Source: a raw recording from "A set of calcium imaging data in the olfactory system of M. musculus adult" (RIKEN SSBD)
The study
In vivo two-photon GCaMP imaging at several levels of the adult mouse olfactory system, comparing activity during nasal airflow (natural breathing, artificial sniffing or continuous flow) and during odors at several dilutions.

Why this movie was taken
It is one trial of many in a series collected to compare airflow and odor conditions; it was not chosen for what it shows and may be uneventful. The mouse is tracheotomized, with artificial sniffing at one cycle per 0.6 s (inferred). GCaMP3 is in mitral/tufted cells; that these are their dendrites in glomeruli is inferred. Odor: guaiacol 1:1000 (inferred from the file label), for 12 s. Stimulus times are not recorded; onset near 55 s is inferred from sampled trials of the series. Both panels show the same 398 x 24 µm strip, 0.66 µm per displayed pixel. Top: fluorescence (gray, fixed contrast, lightly smoothed). Bottom: dF/F against the mean of 48-53 s, blurred by 4 µm: black no change, red +30%, yellow +80%, white +150% or more, blue -25%, cyan -50%. Detector offset is not subtracted. Frames are 0.108 s apart, each the mean of 3 scans, covering 48.0-75.9 s of an 81 s recording. No motion or bleaching correction.

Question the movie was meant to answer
Does fluorescence in this strip change around the odor exposure, where, in which direction and with what time course, and does any change follow the sniff cycle?

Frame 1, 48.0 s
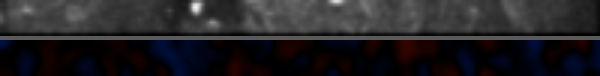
In the olfactory bulb, each glomerulus gathers axons from sensory neurons sharing one odorant receptor, and these release glutamate onto the apical dendritic tufts of mitral and tufted cells. Depolarised tufts admit calcium, which GCaMP3 reports as brighter fluorescence, while periglomerular and short-axon cells restrain both the input and the tufts. Because this mouse breathes through a tracheotomy, a pump probably sets the nasal airflow, one sniff per 0.6 s. Airflow alone can drive some sensory neurons, which are known from other work to be mechanosensitive, so the trial asks what guaiacol adds to that drive, probably from near 55 s.

The strip is long enough to cross several glomeruli, which are typically 50-100 µm wide in mice. Diffuse, faintly textured fluorescence fits packed dendritic neuropil, interrupted by a darker gap that may be a border between glomeruli. The very bright compact spot in that gap, roughly cell-body sized, could be a tufted cell soma or a strongly labelled process; its brightness alone does not show activity.

The tissue appears to be at rest: dF/F is a weak patchwork of small rises and falls that outlines no glomerulus, as expected from noise within the baseline period. One frame cannot reveal sniff-locked activity.

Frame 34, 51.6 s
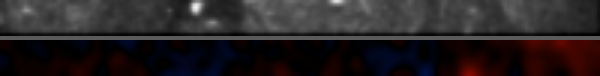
The tufts at one end of the strip, past the oblique bright band, are already following the pump before any odor is due. Their dF/F rises and falls by about 5% either side of baseline every 0.60 s, the inferred sniff period, over the whole 50 µm patch and with an edge at the band. Airflow probably drives these sensory axons mechanically, as reported for about half of mouse glomeruli (PMC13116878), and each puff of glutamate gives the mitral/tufted dendrites a small calcium pulse. The neuropil on the band's central side follows far more weakly, by 1-2%, and the rest of the strip shows almost no such rhythm, so airflow sensitivity differs between glomeruli. Tissue movement is a less likely cause: in-plane shifts are below about 0.1 µm, although a small focal shift cannot be fully excluded.

Inside the central, probable glomerulus a thin curved process brightens by about 20% over 0.4 s around 50.7 s and fades within about half a second, without matching movement. That time course fits a brief spontaneous calcium event in a single dendrite rather than shared glomerular input. The bright soma-like spot shows no sustained change.

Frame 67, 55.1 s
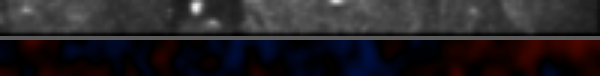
The tufts show no response to guaiacol yet, as expected this close to the inferred onset: odor must still reach the epithelium, and the sensory neurons' cAMP cascade must open their channels before glutamate is released. Apart from airflow-timed ripple, dF/F stays a weak patchwork.

The end patch beyond the oblique band keeps pulsing by about 5% either side of baseline with each 0.6 s sniff, so its raised and lowered moments are phases of one rhythm rather than a build-up toward the odor. This is the resting airflow drive against which any guaiacol response must be judged.

The thin curved process inside the central, probable glomerulus fires again: it brightens by about 20% from 52.6 to 53.2 s and is back near baseline by 54.1 s. A dendritic calcium event is likelier than a dendrite drifting through focus, because the neighbouring tissue does not shift with it and the surrounding neuropil changes by only a few percent. The same process flashes in repeat trials at other times, as spontaneous activity would.

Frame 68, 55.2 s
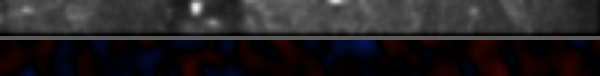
The tufts still show no guaiacol response, and only about 0.1 s has passed, a sixth of one sniff. Weak rises and falls remain scattered along the strip without filling any glomerulus, and the bright soma-like spot is steady.

The end patch beyond the oblique band is sliding down from the crest of its airflow pulse, from about 4% at 55.1 s to 1% now. A change of a few percent in 0.1 s is what its sniff-timed calcium ripple has shown throughout the baseline, so this small fall reflects the pump cycle and should not be read as odor-driven or as inhibition.

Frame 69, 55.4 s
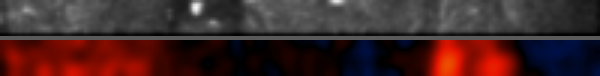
Tufts in two separate parts of the strip have switched on together, probably the first response to guaiacol. Between these frames, about 0.1 s apart, dF/F climbs to about 15-20% across some 100 µm at the end before the dark gap, and to about 25%, locally over 40%, in a 50 µm patch beside the oblique band, on its central side. The neuropil there also brightens in raw fluorescence, while the soma-like spot stays in place and the central, probable glomerulus barely changes. Movement would not readily raise two distant regions and spare that one.

Selective activation fits odor receptors that differ between glomeruli: sensory axons release glutamate, and coupled mitral/tufted dendrites admit calcium together. The two hot spots beside the band may be denser tufts or two glomeruli. The end patch beyond the band dips by about 4%, which is the trough due at this point of its airflow rhythm, so it is no evidence of lateral inhibition. Whether the rise persists, or follows each sniff, cannot be told yet.

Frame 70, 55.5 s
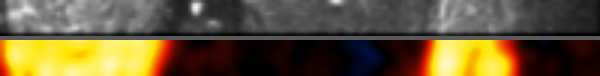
The tufts of two odor-selected glomeruli are now strongly active. In about 0.1 s dF/F climbs from about 15-25% to 95-100% in both regions, and previously dim processes stand out in the raw fluorescence. Such a fast, nearly simultaneous rise suggests a synchronized barrage of sensory glutamate, with voltage-gated and NMDA-receptor calcium entry probably adding to it. Dendritic coupling could help recruit the whole tuft.

The active domains, about 100 and 50 µm wide, have steep edges, and the first stops at the dark gap, supporting that gap as a glomerular border. The two hot spots beside the oblique band have nearly merged, favoring one glomerulus with uneven tuft density, though two remain possible. The central, probable glomerulus stays near baseline, so its receptor is probably little activated or its tufts are inhibited. The end patch, although it follows airflow at rest, is still at baseline while its neighbour is already strongly lit. One rise still cannot show that the odor response is sniff-locked.

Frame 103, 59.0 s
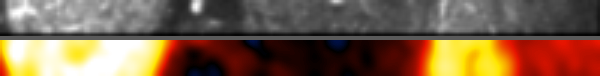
The odor-driven glomeruli now answer each sniff: calcium rises to a high plateau and pulses on it every 0.6 s. Judged from raw fluorescence, both strong glomeruli pass the 150% display ceiling by about 55.7 s and peak near 190% at 56.2 s. The one before the dark gap then swings between about 140% and 180-190% in every cycle. Each airflow pulse probably delivers a fresh burst of sensory glutamate before GCaMP3 has decayed from the last.

The glomerulus beside the oblique band starts to fade within two or three sniffs, its cycle mean falling from about 180% to 105% by 58.7 s while still pulsing. Receptor-neuron adaptation is a likely cause, since strong odor often turns steady glomerular glutamate input into adapting input (PMC8059884); presynaptic GABA-B inhibition is an alternative.

The end patch beyond the band joins about 0.15 s after its neighbour, reaching 30% by 55.7 s and 50% at 56.3 s, then pulsing between about 25% and 45%. Its delay, its later peak in each sniff and its failure to fade with the neighbour fit a third, weaker glomerulus rather than scattered light. The central glomerulus remains near baseline.

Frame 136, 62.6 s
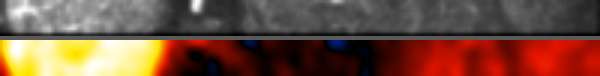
The glomerulus beside the oblique band loses most of its response while guaiacol is probably still present. Its sniff-averaged dF/F shrinks steadily, by roughly a fifth per cycle, from about 85% at 59.3 s to 27% at 62.3 s, and its sniff pulses shrink with it. Over seconds this is slower than GCaMP3's usual decay, so each airflow pulse is probably releasing less glutamate as receptor neurons adapt. Matched glutamate and calcium imaging elsewhere shows that suppressed tuft calcium usually mirrors suppressed glutamate (PMC8059884), which favors falling input over local inhibition of the tufts, though neither is measured here.

The glomerulus before the dark gap dims only slightly, from about 155% to 145% averaged over a sniff, and still swings by 40-50% in every cycle. Odor and airflow therefore keep arriving at full rhythm, and the decline next to the band belongs to that glomerulus's own pathway.

The end patch pulses between about 20% and 45% with each sniff, with no net decline, across a dimmer seam from its fading neighbour. The central glomerulus remains near baseline; its small fixed dips accompany a tissue shift of about 0.5 µm.

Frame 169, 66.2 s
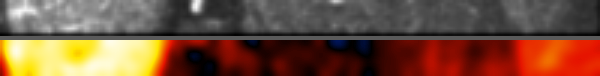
The end patch beyond the oblique band behaves as its own glomerulus: its tufts pulse with every sniff and grow slightly more active while their neighbour weakens. Its dF/F swings by about 20% in each 0.6 s cycle, between roughly 25% and 45%, and its sniff average creeps from about 33% to 40% after 65 s, with one pulse reaching 56% at 65.4 s. The glomerulus on the band's central side drifts from about 27% to 17%, and its pulses are now only a few percent. Odor is probably still present, so receptor adaptation or inhibition is not equal across glomeruli; slower recruitment or relief from inhibition could explain the end patch's late gain.

The glomerulus before the dark gap follows the sniffs most strongly, between about 115% and 160%, on an average that sags gently from about 145% to 133%. Its crests come slightly before those of the end patch in each cycle. A common pump therefore times both, while each receptor population probably sets its own latency and strength. The central glomerulus remains near baseline.

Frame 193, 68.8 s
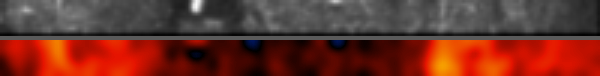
The glomerulus before the dark gap switches off, probably because guaiacol ends near 67 s. Its tufts give two last full sniff pulses of about 150%, at 66.5 and 67.1 s; the next crest is missing, and dF/F falls to about 65% by 67.8 s and 30% by 68.7 s, with only small pulses remaining. As odor clears, receptor neurons release less glutamate; the fall over about a second combines that loss with calcium removal and slow GCaMP3 decay.

The glomerulus beside the oblique band does the opposite. It fades to about 10% by 68.0-68.6 s, then jumps to nearly 50% within 0.2 s at 68.7 s, its thin processes reappearing in place. The jump comes at the same moment in three repeat trials, so it is an off-response rather than a spontaneous burst. Adapted receptor neurons may recover enough, as odor thins, for one airflow pulse to drive them again; release from inhibition is another possibility.

The end patch stops pulsing strongly after 67.2 s but stays near 35-40%, easing to about 27% at the rebound. Its sniff-timed odor drive therefore ends with the others, while its calcium lingers. The central glomerulus stays near baseline.

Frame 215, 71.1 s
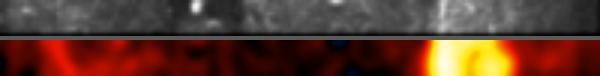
The glomerulus beside the oblique band now fires one growing calcium pulse per sniff, several seconds after guaiacol probably ended. Averaged over the glomerulus, its crests climb from about 47% at 68.8 s to 80% at 69.4 s, 101% at 70.0 s and 107% at 70.6 s, brightest next to the band at about 130%. It sags between them every 0.6 s, and the sags rise too, from 23% to about 70%, because GCaMP3 does not fully decay between pulses. Its bright processes return in place each time, so movement is an unlikely cause.

The sniff-by-sniff growth fits receptor neurons regaining responsiveness while lingering, weaker guaiacol still reaches them with each airflow pulse. Airflow alone is a poorer explanation, since it moved this glomerulus by only 1-2% before the odor, unless the odor has sensitized the pathway. Relief from bulb inhibition could contribute.

The glomerulus before the dark gap keeps small sniff pulses on a fading level, down to about 20-30%, probably as residual drive falls. The end patch eases from about 28% to 16% with little pulsing: it declines late, through slow calcium clearance or inhibition by its active neighbour. The central glomerulus stays near baseline.

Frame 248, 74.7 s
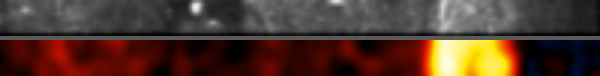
The tufts of the glomerulus beside the oblique band settle into a steady rhythm, one calcium pulse per sniff. From 71.1 to 74.7 s the glomerulus swings every 0.6 s between about 70-85% and 119-127% dF/F, and between roughly 85-100% and 145% in its brightest part. The growth of the preceding sniffs levels off near a cycle mean of 105%. GCaMP3 decay alone could not hold it there, so calcium enters anew with each airflow pulse, long after guaiacol probably ended; slowly clearing odor acting on recovered receptor neurons is the likeliest drive, with recurrent tuft excitation possibly helping.

The end patch loses its remaining response: its sniff average falls from about 17% to 13% near 72 s, 6% by 73.7 s and about baseline at 74.7 s. Falling beside such a bright neighbour argues further against scattered light. Inhibition, fading input or slow calcium clearance could explain it.

The glomerulus before the dark gap also keeps pulsing with each sniff, from about 15% to 25-30%, its residue strongest along one streak, probably denser dendrites. The central glomerulus stays near baseline.

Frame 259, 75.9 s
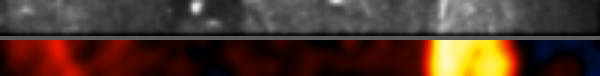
The tufts keep their sniff-timed activity to the end, and two separate glomeruli share the beat without peaking together. Beside the oblique band, dF/F averages about 125% at the crests near 74.9 and 75.4 s and 77-86% between them; the glomerulus before the dark gap swings from about 14% to 26-28%, cresting at about 75.0 and 75.5 s. Measured over the last six seconds, the second trails the first by about 0.15 s, a quarter of a sniff, and repeat trials agree. Each airflow pulse probably triggers sensory glutamate release with a latency set by the receptor population; inhalation-linked glutamate is known to vary in onset between glomeruli (PMC8059884).

Pump-coupled movement is an unlikely cause, because sniff-timed shifts are below about 0.1 µm and the central glomerulus shows only a percent or two of ripple. The end patch sits at baseline, and its airflow ripple is well below the 5% each way it showed before odor. That could be adaptation, residual odor or inhibition by its active neighbour, but no net decrease appears. Lingering guaiacol is a likelier drive than airflow alone for both pulsing glomeruli, since neither pulsed by more than about 2% beforehand.

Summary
In each glomerulus, sensory axons sharing one odorant receptor release glutamate onto mitral/tufted dendrites, whose calcium GCaMP3 reports, while local interneurons restrain input and output. Before odor, the end patch beyond the oblique band, probably a glomerulus, already followed airflow, pulsing about 5% either side of baseline every 0.6 s. At 55.4 s two other probable glomeruli switched on together and peaked near 190% dF/F at 56.2 s. The one before the dark gap pulsed between roughly 110-140% and 150-190% with every sniff until about 67 s, then fell to about 30% by 68.7 s, probably as guaiacol ended. The one beside the band faded from about 57 s to about 10% by 68.0-68.6 s, probably through receptor adaptation. It then rebounded from 68.7 s in one growing pulse per sniff, levelling off between about 75% and 125%. The end patch joined 0.15 s late, pulsed between about 25% and 45%, lost its strong pulses after 67.2 s and returned to about baseline by 74.7 s. The central, probable glomerulus hardly responded, as expected if its receptor binds guaiacol poorly.

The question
Fluorescence clearly changes around the inferred odor exposure: three regions rise while the central one stays near baseline. Their time courses differ: sustained then off, fading then rebounding, and weak with a slow late decline; three repeat trials show the same patterns. No convincing net decrease occurs. Activity does follow the sniff cycle. A 0.60 s rhythm is present in the end patch before odor, in all three regions during odor, and in the two strong glomeruli afterward. Sniff-timed tissue shifts are below about 0.1 µm, too small to explain the large pulses readily. Airflow alone therefore drives the end patch visibly but the other two by no more than 1-2%, so their large pulses need odor or its aftermath. Stimulus times and pump phase are unrecorded, and no odor-free trial was compared, so lingering odor and changed airflow sensitivity cannot be firmly separated after 67 s.

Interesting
First, the glomerulus beside the band rebounds seconds after odor probably ended, at the same moment in four trials. The rebound is clear, its cause is not. Receptor neurons adapted by strong odor may recover as concentration falls; odor habituation and suppressed tuft calcium elsewhere mostly reflect reduced sensory input (PMC4585128, PMC8059884). Measured odor concentration, several dilutions and sensory-axon calcium imaging would separate input from bulb circuitry.

Second, the end patch's airflow pulses are smaller after odor than before, while its neighbour pulses strongly. This could be lateral inhibition or slow recovery of its own receptors; I have low confidence in inhibition. Similarly, a thin process in the central glomerulus flashes spontaneously before odor, and no clear flash occurs from 56 to 74 s in any of four trials, suggesting suppression. Silencing the active glomeruli's input optogenetically would test both.

Third, two glomeruli separated by a quiet one begin responding within the same 0.1 s, yet later one trails the other by about 0.15 s in each sniff. One inhalation probably delivers odor to both, and receptor-specific latency then sets their phase; I am moderately confident. Shifting odor onset relative to recorded pump phase, with faster imaging and different dilutions, would show whether phase carries odor information.

